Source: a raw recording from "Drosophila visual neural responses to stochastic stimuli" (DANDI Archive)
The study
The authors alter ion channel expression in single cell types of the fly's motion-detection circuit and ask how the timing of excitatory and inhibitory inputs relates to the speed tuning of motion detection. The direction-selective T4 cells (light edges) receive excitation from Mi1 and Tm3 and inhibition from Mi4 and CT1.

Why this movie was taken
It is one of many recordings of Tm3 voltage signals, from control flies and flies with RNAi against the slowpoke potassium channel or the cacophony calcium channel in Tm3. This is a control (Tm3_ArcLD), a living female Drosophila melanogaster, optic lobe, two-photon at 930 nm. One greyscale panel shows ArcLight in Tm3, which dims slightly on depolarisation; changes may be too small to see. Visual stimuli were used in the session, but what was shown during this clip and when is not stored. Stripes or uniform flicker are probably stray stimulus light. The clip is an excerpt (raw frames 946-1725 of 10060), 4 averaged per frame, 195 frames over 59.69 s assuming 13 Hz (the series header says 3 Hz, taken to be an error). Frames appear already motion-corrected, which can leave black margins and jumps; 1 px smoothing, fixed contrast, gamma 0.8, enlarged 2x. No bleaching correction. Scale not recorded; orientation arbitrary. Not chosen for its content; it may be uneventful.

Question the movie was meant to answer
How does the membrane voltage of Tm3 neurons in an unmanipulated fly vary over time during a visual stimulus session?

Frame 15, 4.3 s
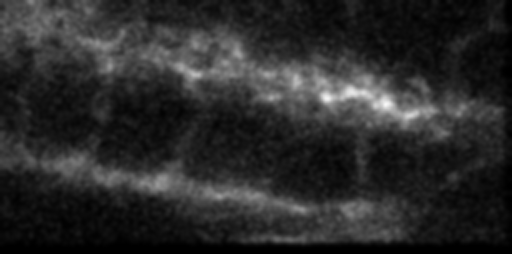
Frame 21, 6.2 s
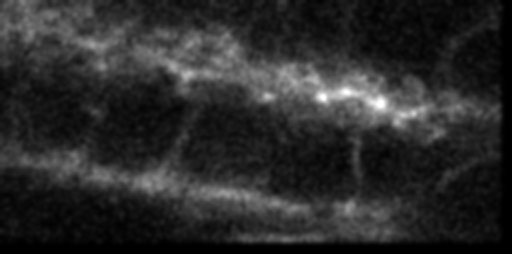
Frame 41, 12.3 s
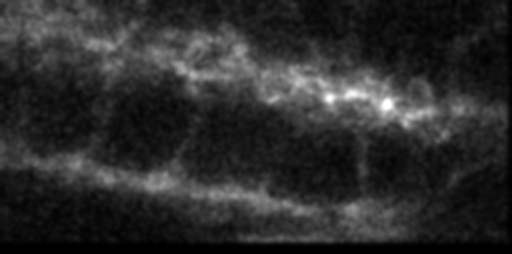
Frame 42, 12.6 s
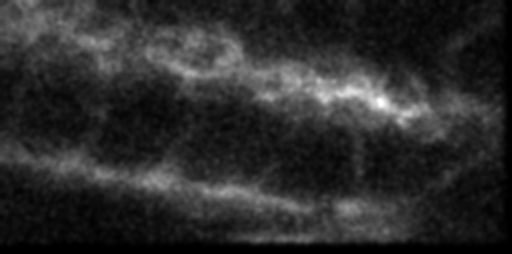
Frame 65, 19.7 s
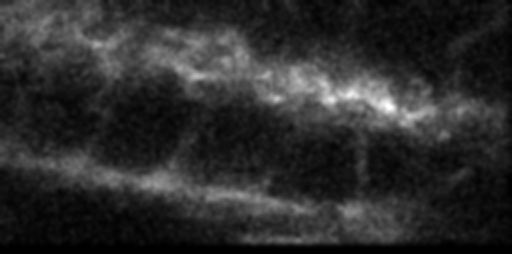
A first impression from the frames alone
Shared few-percent ArcLight dimming about every 10 s. The notes' layer averages show both strata dimming together from about 4.3, 14, 24.6, 34.5, 44 and 54.8 s, too weakly to see by eye. After allowing for focus and sideways motion, the dimmer half of the cycle is about 2% below the brighter half. From established knowledge, ArcLight dims on depolarisation and Tm3 depolarises to light, so a slow light alternation driving the whole population is a reasonable inference. Unexplained: the haze changes by the same fraction, and the notes record a similar cycle in three RNAi flies but not in two other controls, where it should have been detectable. The cause could be voltage, excitation or stray light, or slow stimulus-locked movement.

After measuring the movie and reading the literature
Tm3 neurons dim together every ten seconds
In one of three normal flies examined, the voltage-sensor glow of a whole sheet of motion-circuit neurons drops by 2 to 3 percent for five seconds in every ten, probably because a slow on-off light stimulus depolarised all the cells at once, although the stimulus record needed to prove this is missing.

Two tests that would settle the cause cannot be run: stimulus times are not stored, and there is no voltage-insensitive marker.

Tm3 neurons carry light-increment signals into the fly's motion circuit, and these flies express ArcLight, which dims on depolarisation. The reported slow cycle is real in this control. After removal of trend and measured motion, the arbors oscillate with a period of 10.16 s (9.82-10.54), at the same phase in both halves. All six falls are where the reader put them, four of them clear, two weak. Over the whole clip the shape is about five seconds dimmer and five brighter, 2-3% deep; the second half alone cannot tell a step from a ramp. Both layers take part equally and without measurable lag.

What changes? Stray light would add a fixed amount everywhere; the change is instead proportional to local fluorescence, haze included. Motion is unlikely: shift and focus carry almost no 10 s component, and the change does not follow local sharpness. A detector gain cycle would scale noise as well as signal. In one slowpoke fly that is rejected at every intensity; in the main movie only the dim pixels reject it clearly, while brighter ones fall in between. The haze that puzzled the first reader behaves as out-of-focus Tm3 light would, but a laser-power cycle would look the same and remains open.

The cycle appears in 4 of 6 movies: 1 of 3 controls and 3 of 3 RNAi flies. In the two negative controls an injected cycle of the same size would have been seen. This counts against a universal Tm3 response; different session windows may hold different stimuli. The two slowpoke flies, taken from the same raw frames, agree in phase, and their residuals are weakly correlated, which suggests a session clock.

The best account is a slow stimulus with five-second states driving the population. Tm3 voltage is known to follow luminance, and 5 s ON/5 s OFF flashes are used in this field. The stimulus, which half was light, and voltage itself are inferred.

One lead remains. In 2 of 2 slowpoke flies the cycle is a 4-5 s ramp, while the single cycling control and the cacophony fly are step-like overall, less clearly in their second halves. Losing a potassium channel could slow Tm3, but session window and genotype are fully confounded. Stimulus logs, or control clips from raw frames 6931-7710, would decide.

The source paper could not be opened. As it stands this is probably an expected light response with a confounded hint about slowpoke.

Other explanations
1. Stray stimulus light, <0.03. Against: it would add a similar amount everywhere; the change scales with fluorescence and the additive term is slightly negative.

2. Detector gain or saturation, about 0.05. For: proportional change including haze; noise ratio rises part of the way in brighter pixels of the main movie. Against: dim pixels of the main movie, and all intensities in rec_15982644.

3. Laser power, about 0.08. For: real photons and uniform fraction would look the same. Against: absent in two controls; waveforms differ between flies. Not excluded.

4. Stimulus-locked axial movement, about 0.07. For: no axial measurement exists; in the cacophony fly focus carries a 10 s component (R2 0.16) and regression halves its cycle; slo fly rec_15982746 has two motion dips. Against in the main movie: nothing in shift or focus, and the change is uniform and unrelated to local sharpness.

5. Other ArcLight changes or spontaneous population state, about 0.06. The aligned slo pair speaks weakly against a spontaneous origin.

6. Chance or noise, <0.01.

Processing: four-frame averaging and 1 px smoothing cannot make a 10 s cycle from noise. An aliased fast flicker could give a slow beat, but stray flicker would be additive, which is rejected, and should be sinusoidal, not step-like (inference). Fixed contrast and gamma were inverted; 0.02% of pixels saturate. Excerpting matters most: each clip is 60 s from a different part of the session, with six cycles at most, and may sample different stimuli.

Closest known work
Nearest, PMC8891015 (opened at passages on Tm3): patch-clamp shows Tm3 membrane potential positively correlated with luminance. Same cell type and expected sign. Differs: electrode, single cells, 60 Hz noise, not 5 s steps, no ArcLight. Left as new here: only a slow, population-wide optical version in 1 of 3 controls, without a known stimulus.

PMC13211874 (opened at passages): full-field ON/OFF flashes of 5 s each, 10 s epochs, in Mi1, C2/C3 and T4/T5. Same timing as inferred here. Differs: calcium, not Tm3, and a different study.

PMC8371135 (opened at passages): full-field flashes in Tm9, 2 s with 4 s interleaves. Other cell and timing.

PMC13643278 (opened at passages): ion-channel distribution in the optic lobe; no Tm3 light response in the passages shown.

PMC8637050 (opened at passages): ArcLight dims with depolarisation in fly brain explants; supports the sign only.

PMC9474608 (source), PMC5606228, PMC7003801, PMC4243710: tried, not readable.

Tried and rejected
Local stimulus with cancelling phases in the two negative controls: median tile amplitude at 10 s is about that at other periods (1.04% vs 0.88-1.14%; 0.80% vs 0.55-0.76%), phase concentration 0.13 and 0.47. The second is marginally high; not enough to claim.

Lag between layers: 0.3 s with about 0.2 s error on each.

Haze responding less than arbors as proof of voltage: in the cacophony fly the fraction rises from 0.17% to 3.2% with brightness, but a constant pedestal near 47 units fits.

Fine time-locking of the slo pair at exactly zero lag: weakened once harmonics of the shared cycle were removed.

Gain test in bright pixels: var/mean also rises in slo fly rec_15982746 (0.0175±0.0085 in bright, 0.0096±0.0054 in dim flat pixels, brightness 0.031-0.034) and falls in the cacophony fly (-0.0142±0.0056, mid), so unmodelled noise of about 0.01 exists.

Bleaching: main brightness drifts up; a quadratic trend was removed.

Linking phase across files with different raw windows: not done, because the period error accumulates over tens of cycles.

